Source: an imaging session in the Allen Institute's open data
# Inhibitory neurons in visual cortex track where the stripes fall, and go quiet when the mouse drinks

Inhibitory neurons in mouse visual cortex are usually described as averagers. They pool the output of many excitatory neighbours, so they should report that a pattern is present while losing its details. In this mouse they kept one detail very well. Half of them distinguished two horizontal gratings that had the same stripe width and differed, as far as can be told, only in where the bright and dark stripes fell. Ten randomly chosen cells identified which one was on the screen nine times out of ten, seconds after it had appeared.

That signal rode on a large tide shared by nearly all the cells. During the task their activity rose when the mouse ran and fell almost every time it drank. A small group, enriched in layer 1, barely registered running and burst when the grating changed.

## The circuit and the experiment

Cortical inhibition comes from several families of interneurons. Parvalbumin (PV) cells inhibit the bodies of excitatory cells, and somatostatin cells inhibit their dendrites. VIP cells mainly inhibit other interneurons. Neurogliaform cells, common in layer 1, deliver slow inhibition to the topmost dendrites. Here the calcium indicator jGCaMP8s was targeted to inhibitory neurons as a whole, so any assignment of a cell to a family is a guess.

The recording followed 533 interneurons in the primary visual cortex of one adult female mouse, head-fixed on a running disc. They lay in eight planes, 400 µm wide and 40 to 320 µm deep, each imaged 9.5 times a second. Activity is given as ΔF/F, the percentage by which a cell's fluorescence exceeds its baseline, and differences are given in percentage points.

This was the 15-minute opening stage of training in a change-detection task (Garrett et al., 2020). A stationary grating filled the screen. Every 6 to 12 seconds it switched between horizontal and vertical, 119 times in all. A drop of water followed about 0.12 s later, whatever the mouse did.

Each orientation came in two versions, here called A and B, one being the other turned through 180 degrees. Such a turn can shift the stripes but leaves their orientation and width alone. The images were not available, so the exact shift is unknown, and the labels horizontal and vertical follow the usual display convention.

The mouse ran for 58% of the time. After a change it typically stopped, drank from 0.4 to 2.1 s, and set off again. Its drinking bouts shortened from 2.2 s in the first 30 trials to 1.3 s in the last 30, mostly by losing a tail of slower licks. They did not start reliably sooner (0.44 and 0.40 s), and it kept licking between rewards. Nothing here shows that it had learned to use the grating.

## Half the cells signal stripe position

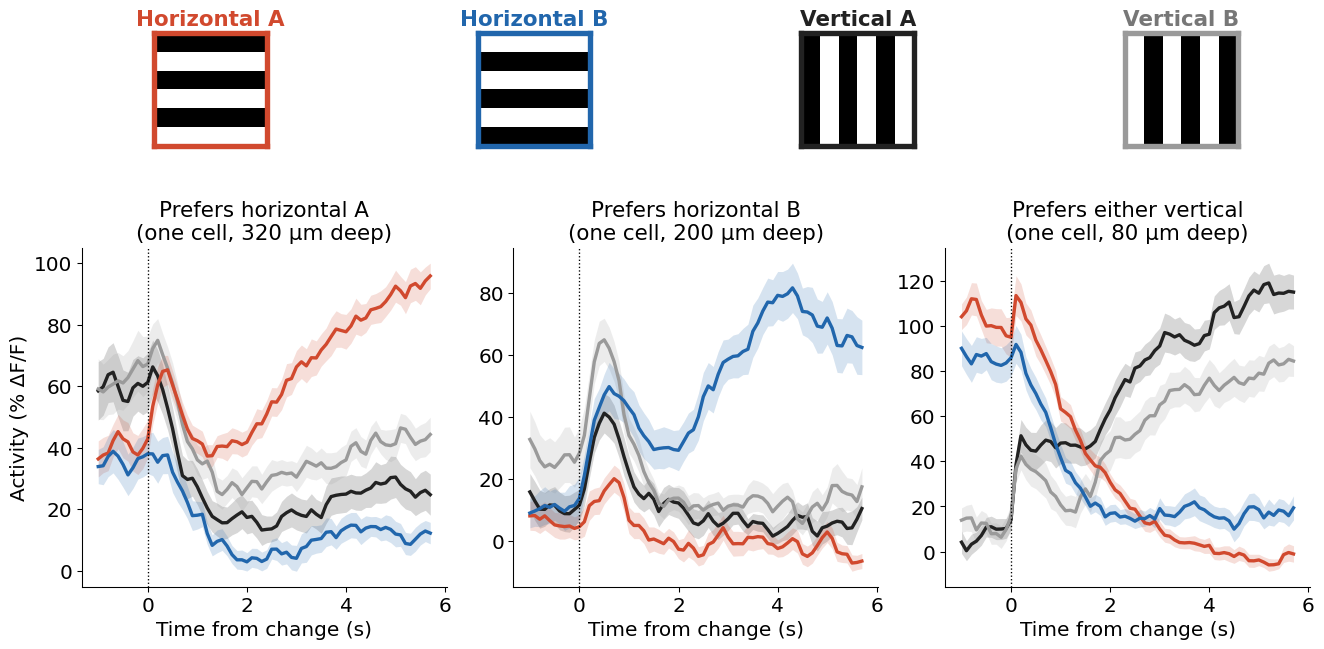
*The four gratings, drawn schematically, and three strongly selective cells. Bands show standard errors. Activity before time zero belongs to the previous grating.*

Between 3 and 5.5 s after a change, 263 cells (49%) responded differently to horizontal A and horizontal B, after allowing for running, licking and slow drift. With the two labels shuffled, typically no cell did. About as many cells, 279 (52%), distinguished horizontal from vertical. Among selective cells, the median difference was 21 points for stripe position and 13 points for orientation. The first cell in the figure averaged 81% ΔF/F for one horizontal grating and 12% for the other.

The preferences belonged to individual cells. Of the 263, 152 preferred A and 111 preferred B, often side by side, which neither stray screen light nor a general change in arousal would produce. Preferences in the first and second halves of the session correlated at 0.81. The count changed little when the glow of surrounding axons and dendrites, the neuropil, was taken into account. The mouse's running and licking predicted the version no better than chance.

The signal was present from the start. In the first 0.6 s after a change, the whole population already identified the horizontal version on 93% of trials. Only 56 cells distinguished the versions that early in their calcium, which builds slowly. In firing inferred from the calcium, about 120 did, as many as in equally brief periods later on.

This is unexpected. Electrical recordings in anaesthetised mice show that PV and VIP cells mostly respond to bright and dark spots in overlapping regions, which should make them rather indifferent to stripe position (Mesik et al., 2015). Overlapping inputs need not be equally strong, however, and a standing pattern could expose any imbalance between them. The protocol's stripes are broad, about 12 degrees each. A cell could therefore be reporting local brightness, or the nearness of an edge, without having a finely structured receptive field.

## The signal is stronger for horizontal stripes and in deeper cells

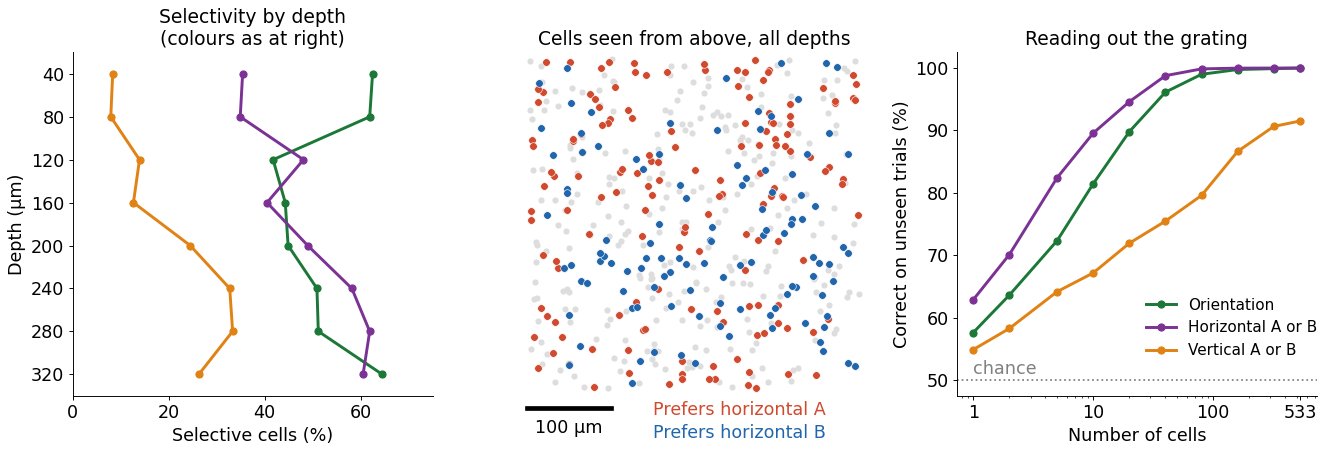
*Left: selective cells at each depth. Middle: preferences for the two horizontal gratings, with unselective cells in grey. Right: how well random groups of cells identify the grating 3 to 5.5 s after it appears.*

The two vertical gratings were much harder to tell apart. Only 108 cells (20%) distinguished them, and 98 of those preferred the same one. Much of this was a shared difference in level, about 5 points across the population, and allowing for the neuropil halved the count. On trials not used to train the readout, ten random cells identified the horizontal version with 90% accuracy, the orientation with 81% and the vertical version with 67%. Forty cells reached 99%, 96% and 75%. The whole population made no errors on the first two questions and reached 92% on the third.

Eye movements offer one explanation. Head-fixed mice move their eyes mainly sideways (Meyer et al., 2020), which would slide vertical stripes across the retina and leave horizontal ones in place. That account suggests more variable responses to vertical gratings, however, and their trial-to-trial variance was no greater (a ratio of 0.97). The vertical stripes may simply have fallen less favourably on this patch of cortex. Without eye tracking, the question stays open.

Selectivity for stripe position was more common in deeper cells. For horizontal gratings it was found in 35% of cells at 40 to 80 µm and 61% at 280 to 320 µm, a difference that held among both clean and noisy cells. For vertical gratings it rose from 8% to 30%, but only from 15% to 21% once the shared level was set aside. Orientation selectivity was similar at top and bottom (62% and 57%) and lower in between.

The deepest planes approach layer 4, where input from the thalamus still carries the position of light and dark. Closeness to that input is a possible cause, as is a changing mix of interneuron families. Optics may also contribute, since much of the rise fell between the upper and lower four planes, which were imaged by separate laser beams.

The favoured grating changed with depth too. At 40 to 80 µm, 30 of 43 selective cells preferred horizontal B, whereas at 280 to 320 µm, 72 of 99 preferred A. The neuropil reversed in the same way.

Across the cortical surface, preferences formed only a faint map. Selective cells in different planes, but within 50 µm of the same vertical line, shared a preference 56% of the time. Cells more than 150 µm apart did so 50% of the time. Measured against the average for its depth, a cell's preference correlated at just 0.19 with that of its neighbours above and below, though this exceeded chance. For the neuropil the same figure was 0.71. The tissue as a whole thus holds a smooth pattern, probably the stripes projected onto the cortical map of visual space. Single interneurons depart widely from it, as though each drew on its own biased sample of inputs.

## Every change brings a surge, and drinking brings a dip

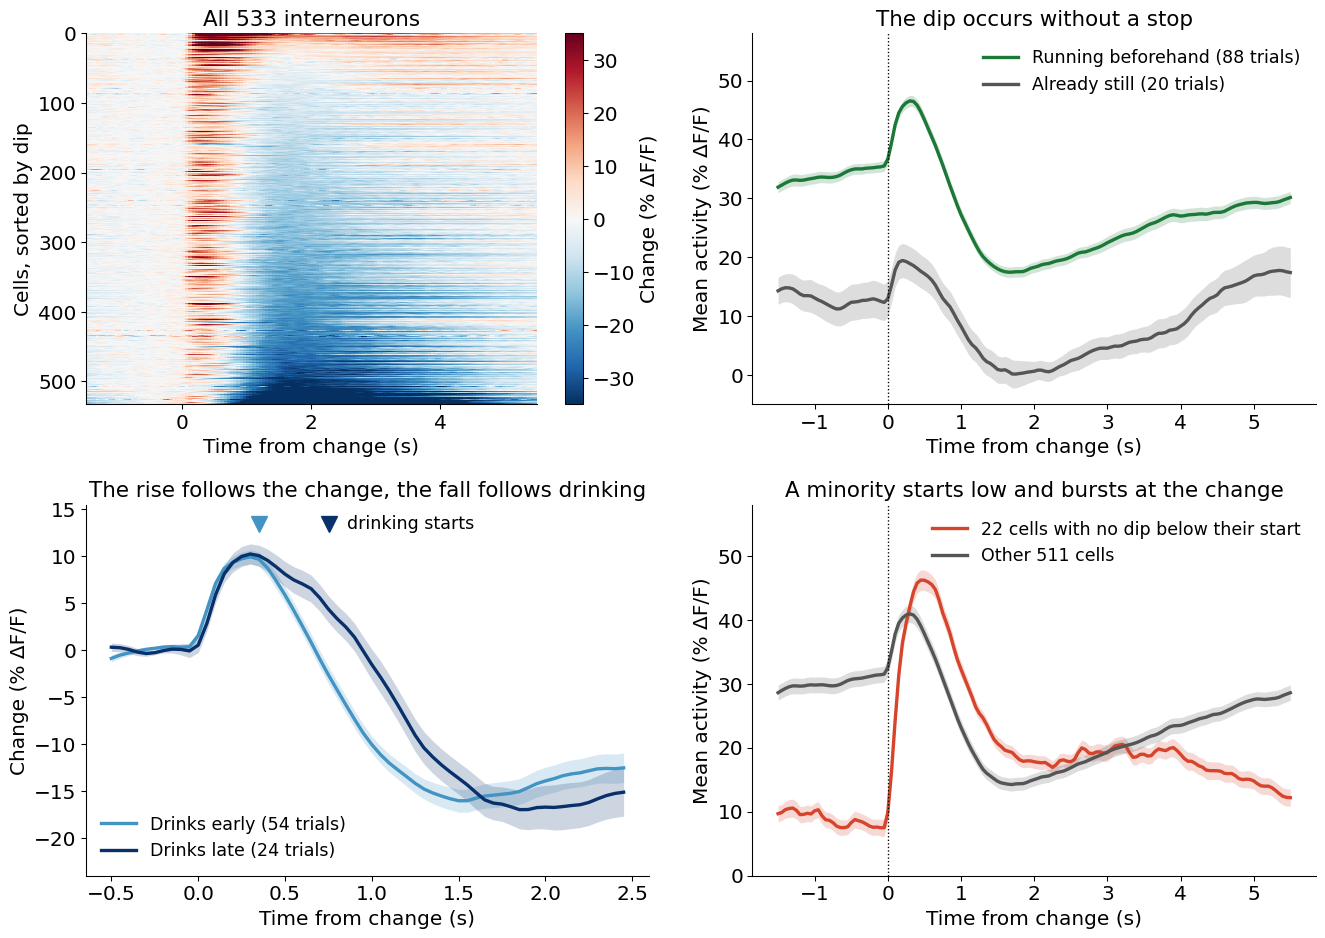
*Responses to the change and the water. The right panels show activity levels; the left panels show differences from just before the change.*

The population responded within 0.1 s of a change, before the water was released. Mean activity climbed from 30% to a peak of 41% at 0.3 s, and 407 cells (76%) took part. The very first appearance of the grating, which brought no water, also produced a surge. Its onset is therefore best read as visual.

A larger movement in the opposite direction followed. By 1.7 s mean activity had fallen to 14%, and 462 cells (87%) were reliably below their earlier level. The dip occurred on 113 of the 119 trials and was similar for all four gratings. Surge and dip were both present on the first trial, and neither showed a reliable trend over the session.

The fall followed the mouse's drinking. When drinking began late, the surge rose on time but lasted longer. Across trials, the time of the fall correlated with the start of drinking at 0.61, reaching its midpoint about half a second afterwards.

Stopping explains only part of this. The dip was 17 points on the 88 trials that interrupted a run. It was still 11 points on 20 trials when the mouse was already stationary, whereas stationary periods without a change showed no fall. The much shorter bouts of licking between rewards produced no comparable dip. Movement of the brain is also an unlikely cause. Nearly all cells dimmed together, and on stationary trials the dip shrank to almost nothing when the cells were already quiet.

The likeliest reading is that settling down to drink withdraws a steady excitatory drive tied to arousal and exploration. The session cannot prove this, because every change was rewarded and some of the dip could be an after-effect of the visual surge. It is also unknown whether excitatory cells were released from inhibition or fell quiet too.

Other work found that reward activates most VIP cells across the cortex during early learning (Szadai et al., 2022). No widespread, lasting activation appeared here. A brief one could be hidden within the surge.

## A minority, enriched in layer 1, bursts at each change

Twenty-two cells (4%) remained above their earlier level while the mouse drank. They made up 8 of the 48 cells at 40 µm, within layer 1, but only 14 of the 485 deeper cells. Their surge averaged 28 points, against 8 for the rest. Cells picked by this property on half the trials behaved the same way on the other half.

What set them apart was a low start and a large burst. They sat at 8% before a change, when other cells were at 31%, and peaked at 46%. They then fell steeply, like the rest, to 20% during drinking, against 15% for other cells. Their inferred firing had largely subsided by then, so some of what remained was probably lingering calcium.

These cells barely registered running, which raised their median activity by 3 points, against 19 for other cells. Licks between rewards did not excite them. The first, unrewarded grating raised them by 27 points, against 11 for the rest, which suggests that they signal visual events and do not need water to respond.

Layer 1 neurogliaform cells are known to impose prolonged inhibition on the distal dendrites of excitatory cells, and in auditory cortex their responses change with learning (Abs et al., 2018). If some of these 22 belong to that family, inhibition would briefly shift towards the dendritic tips just as reward arrives. That is a guess, and most cells even at 40 µm (30 of 48) dipped with the majority.

## During the task, running lifts almost the whole population

Away from the rewards, mean activity was 33% during running and 12% during stillness. Running raised the activity of 426 cells (80%) and lowered it in only nine. The effect saturated early. Activity was 32% at 5 to 10 cm/s and 33% above 20 cm/s, so the population said little about how fast the mouse was moving.

Running alone was not always enough. In the 20 seconds before the first grating, the mouse ran at about 34 cm/s, yet mean activity was only 15%. That is a single episode, but it suggests that the lift also depends on what is on the screen or on engagement in the task.

Activity during the task was dense. The median cell spent about a third of the session clearly above its own floor. Only seven cells had the strongly lopsided distribution that comes from rare, large events on a quiet background. Most drifted between higher and lower levels over seconds.

Nine in ten pairs of cells were positively correlated, with a mean of 0.19. Horizontal distance mattered little: correlations were 0.23 within 50 µm and 0.19 beyond 300 µm in the same plane. Depth mattered somewhat more, with 0.22 between adjacent planes and 0.15 across 240 µm or more.

Such wide, saturating modulation fits a broadcast state signal, such as acetylcholine, amplified by the local network. It agrees with the finding that running increases VIP, somatostatin and PV activity alike during visual stimulation, but less uniformly in darkness (Pakan et al., 2016). Running and arousal could not be separated here.

## The stripe signal stalls during drinking, then returns

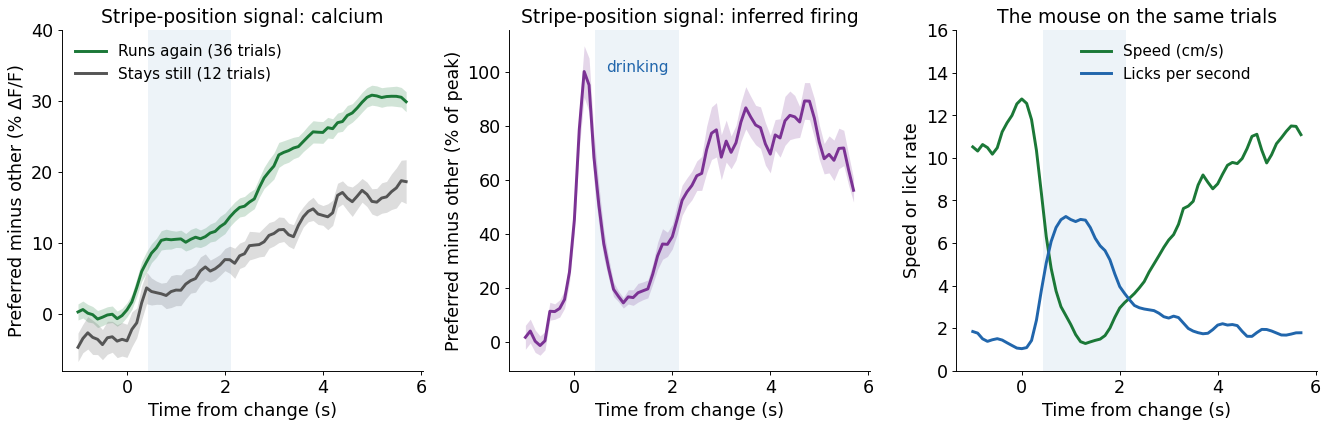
*The difference between preferred and other horizontal gratings, with preferences determined on separate trials. Shading marks the typical drinking bout. Inferred firing is smeared in time, so it starts slightly early.*

Responses to an unchanging image usually fade. The stripe-position signal instead reached 9 points within the first second, stalled while the mouse drank, and then climbed to 27 points by 5 s. Cells chosen for their early selectivity also gained, from 16 to 22 points. In the final second of the 20 horizontal gratings that lasted more than 8 s, the population identified the version every time.

Some of the climb probably reflects calcium building up in steadily firing cells. Firing inferred from the calcium shows three stages: a burst at the change, a lull during drinking, and a sustained return. In the lull, the selective signal was roughly a quarter to two fifths of its later size, depending on how firing is estimated.

Running went with a stronger return without being necessary for it. At 3 to 5.5 s the signal had gained 27 points on the 36 trials when the mouse ran again, and 18 points on the 12 when it stayed still. The readout was correct on all 12.

Behavioural state therefore appears to scale the visual signal as well as adding to it, although the indicator's nonlinear response could exaggerate this. Shared excitation could do it by holding cells above threshold, where a small difference in visual input becomes a large difference in firing. Small eye movements could also keep refreshing the image.

## The grating may hold some cells down

When the task ended and the screen presumably went blank, about a quarter of the cells (137) rose by more than one standard deviation of their usual activity, and only 25 fell as far. The comparison is with running in the last two minutes of the task, at about the same speed (15 against 17 cm/s). Similar stretches of running within the task produced up to 65 such rises. The largest rises stood out more clearly: 49 cells climbed by over two standard deviations, against at most three in those stretches. The cells that rose had been slightly weaker responders to changes, with a median surge of 6 points against 8 for the rest.

VIP cells are known to be suppressed by high-contrast gratings (Millman et al., 2020), so release from that suppression is a natural explanation. The evidence is thin, though. This happened once, and the rewards stopped at the same moment. In the 20 seconds before the task, cells ranked in a loosely similar order (correlation 0.39), but only 24 were raised by a standard deviation.

## What this suggests about the circuit

In this one mouse, at the start of training, the interneurons carried two messages together. Their common level followed what the animal was doing, and the differences among them described the image, down to the position of its stripes. Stripe position had no bearing on reward, so its strong representation probably reflects wiring that precedes the task. Whether learning prunes that detail, or reshapes the dip and the few cells that burst at each change, would take later sessions to show.

